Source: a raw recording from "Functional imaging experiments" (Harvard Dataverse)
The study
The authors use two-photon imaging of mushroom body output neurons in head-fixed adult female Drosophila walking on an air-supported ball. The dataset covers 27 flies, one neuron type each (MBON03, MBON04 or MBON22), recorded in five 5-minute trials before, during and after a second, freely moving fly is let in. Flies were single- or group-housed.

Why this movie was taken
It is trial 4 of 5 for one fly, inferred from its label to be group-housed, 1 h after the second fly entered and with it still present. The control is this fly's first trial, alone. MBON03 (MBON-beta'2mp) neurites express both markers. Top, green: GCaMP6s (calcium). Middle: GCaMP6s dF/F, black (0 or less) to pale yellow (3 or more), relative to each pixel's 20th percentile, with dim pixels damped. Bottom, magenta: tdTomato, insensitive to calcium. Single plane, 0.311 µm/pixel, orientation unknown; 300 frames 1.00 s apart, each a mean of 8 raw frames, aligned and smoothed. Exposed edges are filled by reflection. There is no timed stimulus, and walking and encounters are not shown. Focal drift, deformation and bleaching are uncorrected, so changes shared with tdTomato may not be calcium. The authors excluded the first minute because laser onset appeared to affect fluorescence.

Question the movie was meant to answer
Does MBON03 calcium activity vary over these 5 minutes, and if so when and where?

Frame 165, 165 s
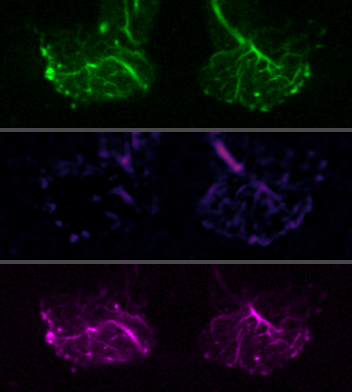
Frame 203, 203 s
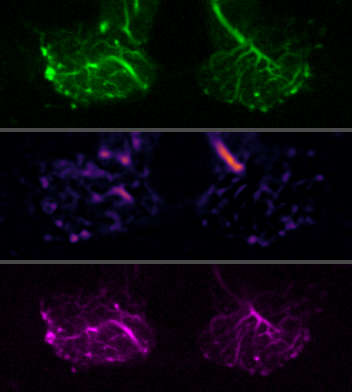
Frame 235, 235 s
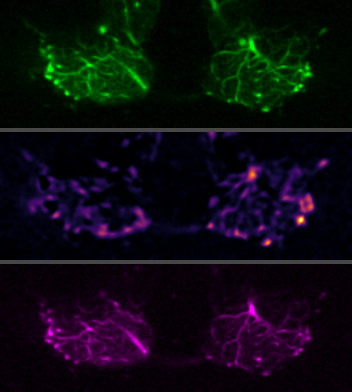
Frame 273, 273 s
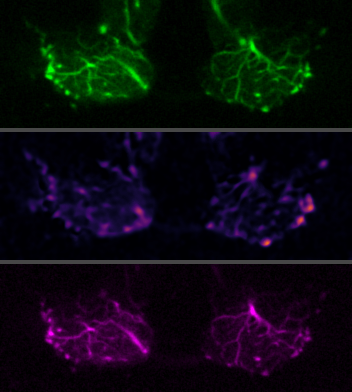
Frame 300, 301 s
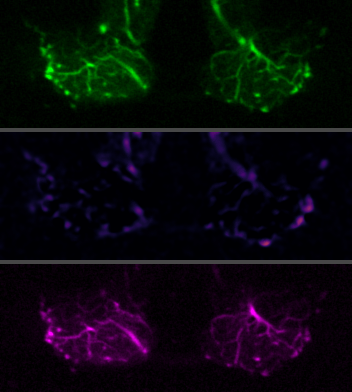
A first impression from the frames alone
The two MBON03 arbors trade dominance within about 10 s, ending in a nearly one-sided calcium rise. At 273 s the arbor opposite the stout neurite has a diffuse dF/F glow while its partner is patchy. At 274 s both are filled. By 283 s only the stout neurite's arbor is filled, including the spaces between its branches, and the opposite one is down to its rim and a few branches. tdTomato keeps nearly the same branches on both sides, and the earlier notes measured changes of 5% or less against about 35% in the GCaMP6s/tdTomato ratio. Inference: part of the drive is hemisphere-specific. Speculatively, it could follow a turn, a one-sided sensory cue from the other fly, or lateralised dopamine or Kenyon cell input. If real, it means averaging the two sides would hide part of the signal.

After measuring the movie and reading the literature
Left and right MBON03 calcium briefly diverge
In one fly, once, the matching memory-output arbors on the two sides of the brain, which usually brighten together, diverged for a few seconds as one rose about 30% while the other stayed nearly level; similar divergences also occur in this fly when it is alone, and their cause is untested.

The tests that would settle this could not be run: a second plane to exclude roll, unsmoothed raw frames, ball yaw and the other fly's position, and other flies. What follows concerns one event in one fly.

MBON03 has one cell per hemisphere, with dendrites in the opposite lobe, so the two arbors should report two neurons. The first reader saw them trade dominance and end nearly one-sided.

A side-biased rise is present. Relative to tdTomato, the stout-neurite arbor rose from 1.00 of its median at frame 271 to 1.35 at 282 and returned to 0.99 by 290. The other arbor went 1.14, 1.11, 1.07, and tdTomato changed little. Compared with frames whose tdTomato image was most alike in both arbors, the right-minus-left difference exceeded all 12 matches in 5 of the 7 frames 279-285, and fell below them at 271. A planted one-sided 20% rise was recovered and a two-sided one gave zero.

The wording is too strong. The left arbor did not hand over its signal: from 271 to 282 it changed by -0.02 log units while the right gained 0.29. It stayed above its median when the dF/F panel made it look empty. Opposite-direction changes in plane-similar pairs are rare, 3 of 163.

Several measurements go against independent activity. Regression on tdTomato shape reduces the difference at 282 from 0.19 to 0.13 or 0.08. A shared signal with a larger right gain removes most of the difference at 279, though not at 271, 273 or 282. Over the whole movie only 40 of 215 frames lie outside their matches, with about 33 expected. The window is the highest of 233 but was chosen after being seen, and a detrended event search did not select 279-283.

Processing matters. Per-pixel F0 exaggerates the left loss. Averaging 8 raw frames and smoothing could blur small motions within a second. A single-plane recording could show a roll that alters green more than red.

All four other trials of this fly contain runs of at least three out-of-range frames, the alone trial included. The second fly is therefore not required, and no change over trials can be assigned to it.

At about 60%, I read this as partly independent calcium in two homologous cells on a mostly shared signal (correlation 0.62-0.81). Input, excitability, dopamine and turning are all untested. The nearest opened paper shows lateralised output-neuron activity in larvae given one-sided odour. What remains new is an unstimulated difference in adult MBON03. I did not find it reported, but the dataset's own paper was not found. The archive holds ball and tracking data that could test the behavioural link.

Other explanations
1. Focus, roll or deformation with depth-dependent green/red ratio (about 25% as the main cause). For: the ratio differs between structures; tdTomato shape predicts part of R-L (cross-validated R2 0.22 here, 0.82 at 2 h); the plane wobbles within 271-283. Against: R-L at 279 and 281-284 exceeds all jointly matched frames, and no tdTomato dip is flagged after frame 229. A roll that changes green but not red is not excluded.

2. One shared signal with larger gain on R (about 12% alone). For: R varies more than L in all five movies, and the gain-1.46 fit absorbs most of 279. Against: it leaves 271 at -0.192, 273 at -0.146 and 282 at +0.136, with residual SD 0.068; R rose 0.289 from 271 to 279 while L changed 0.027.

3. Display artefact of per-pixel F0. It exaggerates the left loss but is not the source of the ratio change.

4. A second labelled cell, MBON04. It is bilateral with sparse dendrites, and leak into it is reported for another MBON driver. It would add shared signal, so it does not explain divergence. The driver here was not stated in anything read.

5. Turning, the other fly's bearing, lateralised dopamine. Not testable here. Divergences occur alone, so the second fly is not required.

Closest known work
- PMC13537232 (opened at passages; larval mushroom body, Sci Adv 2026) is the nearest. Same: some output neurons carry left-right differences, and one-sided activation biases turning. Differs: larva, one-sided odour, other neurons. It notes that adult olfactory receptor neurons project bilaterally, so adult olfactory drive should be more symmetric.
- PMC4273437 (opened at passages; Aso 2014). Anatomy: one MBON-beta'2mp per hemisphere, dendrites contralateral. No activity comparison in the passages read.
- PMC4416108 (opened at passages; Owald 2015). Odour imaging of M4/M6, with hemispheres scored separately where possible as independent samples. The passages read do not compare ongoing left and right activity.
- PMC10588983 (opened at passages). Steering neurons downstream of MBONs; no left-right MBON imaging in the passages read.
- PMC12889419 (search result only). Preprint of the larval study.

Left as new: an unstimulated left-right difference in adult MBON03, in one fly, if it is calcium.

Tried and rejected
- Regression on tdTomato shape as the main correction: cross-validated R2 was -1 to -8 in the alone movie, which has large tdTomato dips, so image matching was preferred. It shrank the effect and is reported as evidence against.
- A detrended event search did not select 279-283.
- Strict pair matching (correlation above 0.996) left too few pairs. At 0.993, differences 5-15 s apart have SD 0.063 against 0.033 at 1 s. This fits slow real differences or slow drift. The key pairs 271-282 and 273-282 (tdTomato correlations 0.985-0.991) miss that threshold.
- Opposite-direction pairs were rare: 3 of 163 here, 0 of 140 alone, 6 of 175 before, 5 of 117 during, 1 of 305 at 2 h. 'Trading dominance' was dropped.
- Medial and lateral R as separate units: they correlate at 0.94, so this was dropped.
- The most negative matched R-L, -0.33 at frame 198, lies beside tdTomato dips at 196 and 199 and was not counted as calcium.

